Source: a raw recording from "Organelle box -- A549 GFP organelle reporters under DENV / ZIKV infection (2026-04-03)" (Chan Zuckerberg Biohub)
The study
Live A549 human lung adenocarcinoma cells, each well carrying one GFP-tagged organelle marker, were imaged in 3D every 6 h on a spinning-disk confocal: two uninfected wells, one with dengue virus and one with Zika virus. Filming began a few hours after virus was added to the infected wells; no dose is given.

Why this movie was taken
It is one uninfected control field (well B5), one of 14 control fields with this marker, for comparison with 9 dengue and 9 Zika fields. It was not chosen for any event and may be uneventful. Left: GFP-tagged GOLGA2, a Golgi marker, as the archive's maximum projection, which may not span the whole cell depth; gamma 0.7, fixed contrast, brightest parts can saturate. Right: label-free phase of the same field, one plane. Four frames, at 0, 6, 12 and 18 h after the first; 0.352 µm per pixel at full movie size. Cells can move, divide or detach unseen between frames. Bleaching, drift and focus are uncorrected. Fields of one well may overlap and are not independent replicates.

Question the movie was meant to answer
Without virus, what do the GOLGA2 signal and the cells look like over 18 h, as a baseline for the infected wells?

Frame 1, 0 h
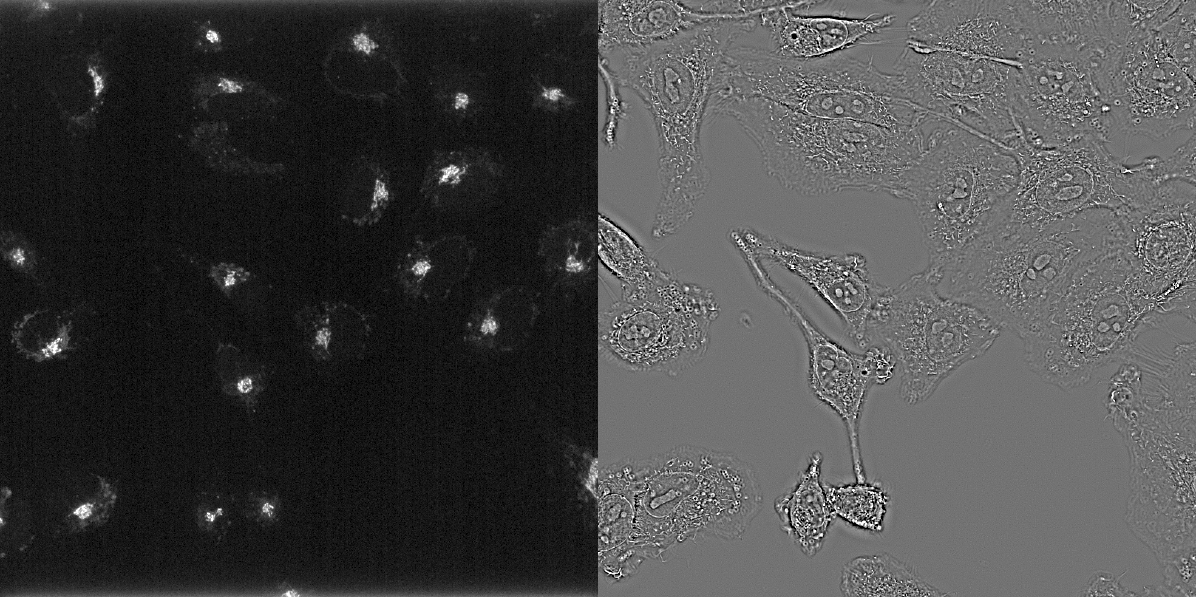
These A549 lung carcinoma cells keep the Golgi, where secretory cargo is sorted, gathered close to the nucleus, as GFP-tagged GOLGA2 (GM130) shows; secretion itself is not reported here. GM130 is a cis-Golgi matrix protein, known from other work to help tether incoming ER-derived vesicles and link stacks into a ribbon. Dynein normally gathers that ribbon along microtubules near the centrosome, and mitosis temporarily disperses it. Dengue and Zika viruses use ER membranes for replication and the Golgi for virion maturation and export, so this uninfected well shows how much Golgi shape varies without virus.

Most cells here hold a compact Golgi typical of interphase: one knotted GOLGA2 cluster beside the nucleus, in several extended by fainter strands curving around the nuclear edge. In other human cells the Golgi is compact in G1 and spreads around the nucleus in S and G2 (PMC7290758), so cell-cycle stage may explain part of this variety. One spread cell in the upper group has only a weak, scattered crescent, perhaps from low expression or a looser Golgi, so dispersed signal already exists without infection.

The culture is subconfluent. Flat cells with clear nucleoli adjoin neighbours or open substrate, while spindle-shaped cells extend long processes, suggesting migration. Two small, touching cells below them, each with a small Golgi, could be recent daughters, though no division was seen. No cell is clearly in mitosis; a blebby body beside one spindle cell may be a dying cell or debris.

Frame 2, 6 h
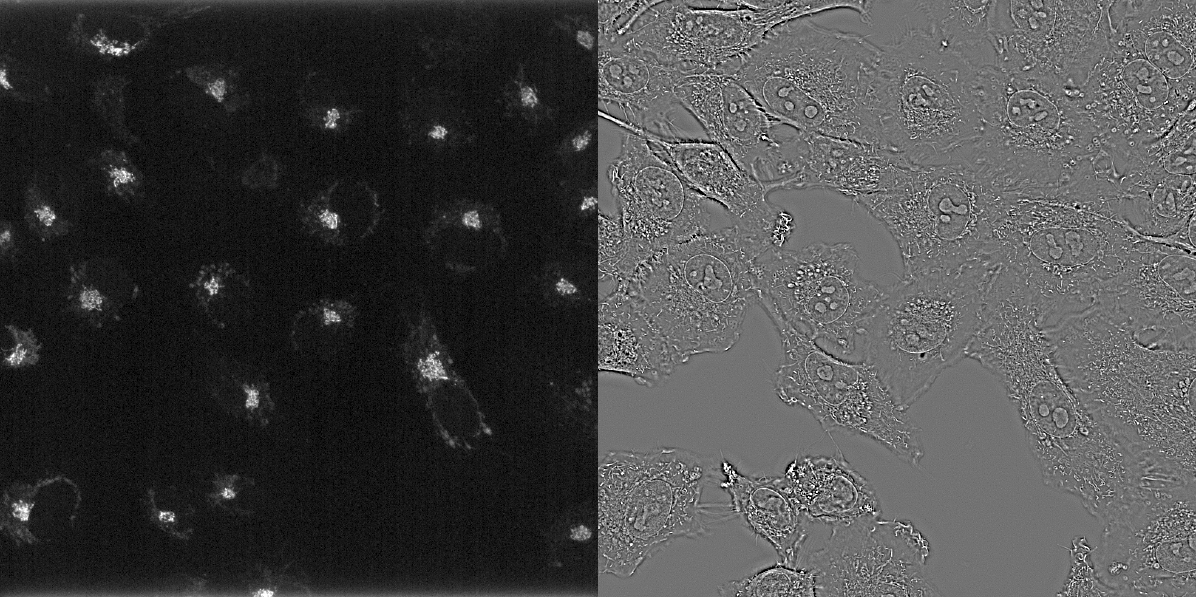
The uninfected cells are spreading over open substrate while keeping their Golgi assembled. Bare substrate has fallen from roughly 40% to 20% of the field. GOLGA2 still forms one dense knot beside the nucleus in nearly every cell, some with faint strands running around the nuclear edge. This fits continued dynein-driven gathering of Golgi stacks, which these frames cannot show directly. A few cells remain dim or diffuse, and one broad, flat cell at the field's margin carries GOLGA2 as separate spots with no knot in view, so loose forms persist without virus.

The long spindle processes in mid-field are gone, and flatter, polygonal cells with prominent nucleoli now occupy that area. Their Golgi knots keep nearly the same arrangement relative to their neighbours, so these are probably the same spindle cells, which have withdrawn their processes and spread almost in place. Identities are still not certain after 6 h, and a shared sideways displacement of several cells may be partly stage drift.

The lower pair, likely the same two cells, has spread with each Golgi still compact. That is compatible with daughters re-spreading after division, but does not prove it. One elongated cell beside the open area has a broader Golgi knot, with GOLGA2 strands outlining its nucleus. No rounded mitotic cell is evident.

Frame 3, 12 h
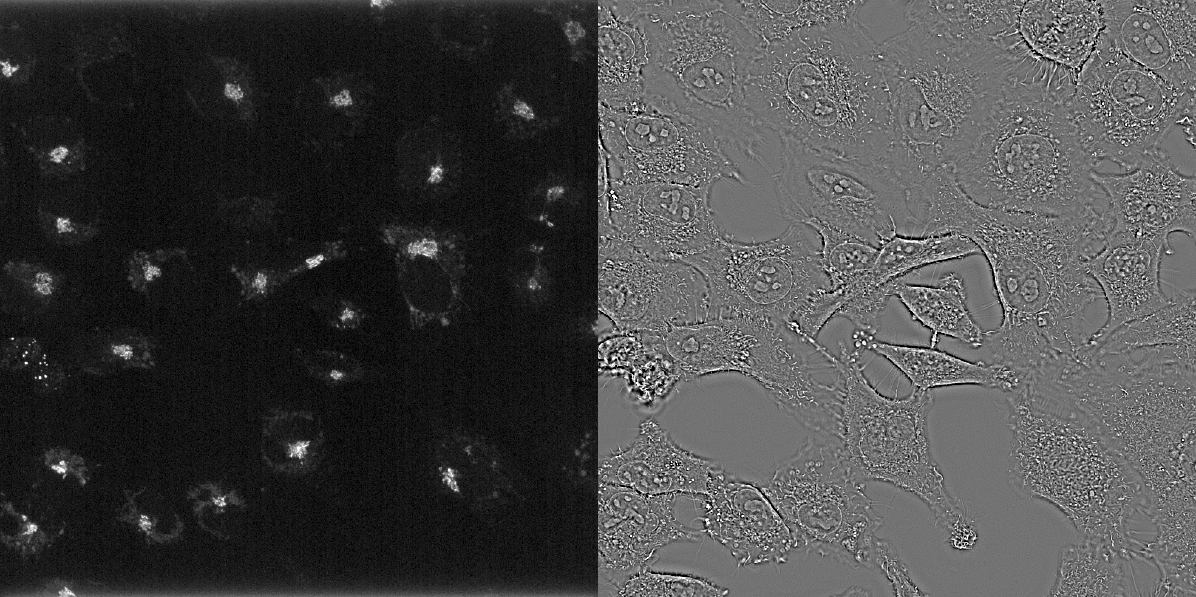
The uninfected population now shows likely signs of both cell division and cell death, and the Golgi loosens in each. At the upper edge, one cell about 30 µm across has rounded up on radiating retraction fibres, and only a faint GOLGA2 haze lies there. This fits mitosis, when GM130 phosphorylation accompanies Golgi vesiculation (PMC6754406), although chromosomes are not clearly resolved and weak expression could add to the dimness. At the left edge, a coarse, blebby body in two lobes has GOLGA2 in separate puncta rather than a knot. It is more likely dying than dividing; caspases cleave golgins in other apoptotic cells (PMC4635215).

Two adjoining cells toward the right edge each carry a split Golgi: a knot on the far side of the nucleus and a smaller, bright cluster on the side facing the neighbour. This mirror symmetry suggests sisters still rejoining Golgi pieces after division. In another uninfected field of this well, rounded daughter-like pairs likewise hold two clusters each.

Mid-field, several small, angular cells with thin processes now lie where larger flat cells were, two of them joined by a short bridge. They may be daughters re-spreading after unseen divisions, or migrants. Each has a compact GOLGA2 cluster, one drawn out along its narrow cell, so the Golgi conforms to cell shape. A cell with strands encircling its nucleus lies roughly 40 µm from where one lay at 6 h; it may have migrated or be a different cell.

Scattered GOLGA2 alone therefore cannot indicate infection.

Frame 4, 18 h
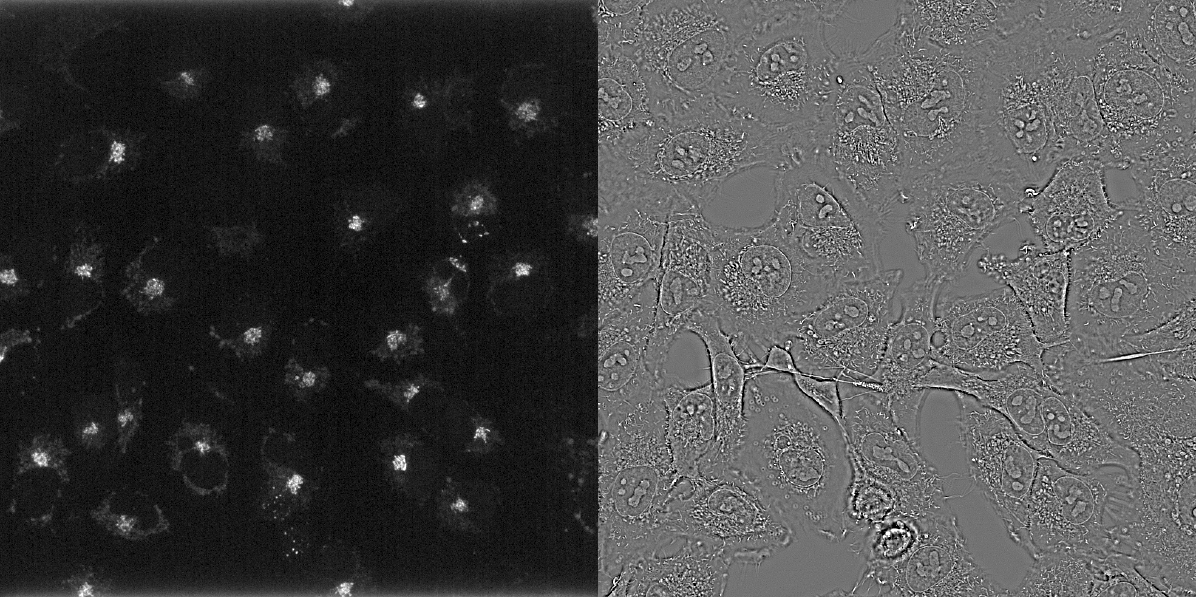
The uninfected cells are filling the substrate and most still hold their Golgi together. Bare substrate has shrunk to under about 10% of the field and GOLGA2 clusters have increased to about 30, probably through division and spreading, though movement into view also contributes. Most nuclei have one dense GOLGA2 knot beside them, so the compact arrangement survives this crowding and reshaping.

Mid-field, the small angular cells have given way to flatter cells and a network of thin strands. Two small triangular swellings along those strands lack a GOLGA2 knot, so they are probably retraction tails or stretched processes rather than whole cells.

A few cells have a looser Golgi. Two touching cells again show the mirror-image split: one angular cell has a knot plus a bright cluster toward its neighbour, and that neighbour has its knot on the far side and bright puncta over the nucleus, toward the first. They are probably the same likely sisters as at 12 h, displaced, so their Golgi may stay divided for hours. Lower down, two touching round bodies only about 15 µm across contain a few separate puncta with no clusters. They resemble the blebby body seen at 12 h and are probably dying; the dense knot beside them appears to belong to a flat neighbour. In another uninfected field of this well, larger rounded pairs resembling late-mitotic daughters instead hold bright, regathering Golgi clusters. Neither the earlier rounded cell nor the blebby one can be followed to its outcome.

As a baseline, compact Golgi dominates throughout, with occasional dim, split or punctate forms without virus.

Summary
Uninfected A549 cells receive and sort ER-derived cargo through the Golgi. GM130 (GOLGA2) marks its cis side, and other work shows dynein gathering the stacks near the centrosome. At 0 h most cells held one compact GOLGA2 knot beside the nucleus, while the culture was subconfluent and included spindle-shaped cells. By 6 h these had probably withdrawn their processes and spread, with their Golgi still assembled. At 12 h one cell at the upper edge had rounded on retraction fibres over only faint GOLGA2, consistent with mitotic Golgi dispersal, and a blebby body with separate puncta was probably dying. Two adjoining cells, probably sisters, carried mirror-image split Golgi, and a similar pair was present at 18 h. By 18 h bare substrate had fallen from roughly 40% to under about 10% of the field, and GOLGA2 clusters had risen from just over 20 to about 30, through some mix of division and movement into view. Most cells still kept a single juxtanuclear Golgi, so this organization was common throughout, although secretion itself was not measured.

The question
Without virus, the usual GOLGA2 signal is one dense juxtanuclear knot, sometimes with strands around the nucleus, in cells that spread, move and become more crowded. All four frames show this. Exceptions are a dim, diffuse Golgi (0, 6, 12 and 18 h), separate spots in a flat cell at the margin (6, 12 and 18 h), probable mitotic loss (12 h), paired split Golgi (12 and 18 h) and probable death-related puncta (12 and 18 h). Infected wells must therefore be judged by how often such forms occur, alongside cell shape. The movie answers the question partly: the typical form is clear, but one field, 6 h intervals and a saturating projection cannot give reliable frequencies, intensity trends or cell fates.

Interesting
1. A dim, diffuse GOLGA2 patch lies in a similar upper-central region in all four frames. It could be one cell with stably low tagged expression or a lastingly loose Golgi. Continuity is moderately likely, the cause unknown. Frequent imaging, then staining for endogenous GM130 and another Golgi marker, would separate these.

2. GOLGA2 strands curve around the nucleus in some cells at every time point, most fully in one elongated cell at 6 h. In other human cells the Golgi is compact in G1 and extends around the nucleus in S and G2 (PMC7290758), so these may be cells nearing division; tagged protein on other perinuclear membrane is the alternative. The pattern is clear, its cause is not. A cell-cycle reporter with trans-Golgi, ER and centrosome markers in 3D would test this.

3. Two touching cells carry mirror-image split Golgi at 12 h, and probably the same two at 18 h. They may be sisters whose two Golgi pieces have not yet merged, or neighbours with loose Golgi by chance. That they are sisters is moderately likely; no division was seen. Imaging every few minutes from mitosis onward, with photobleaching to test whether the pieces are connected, would decide.

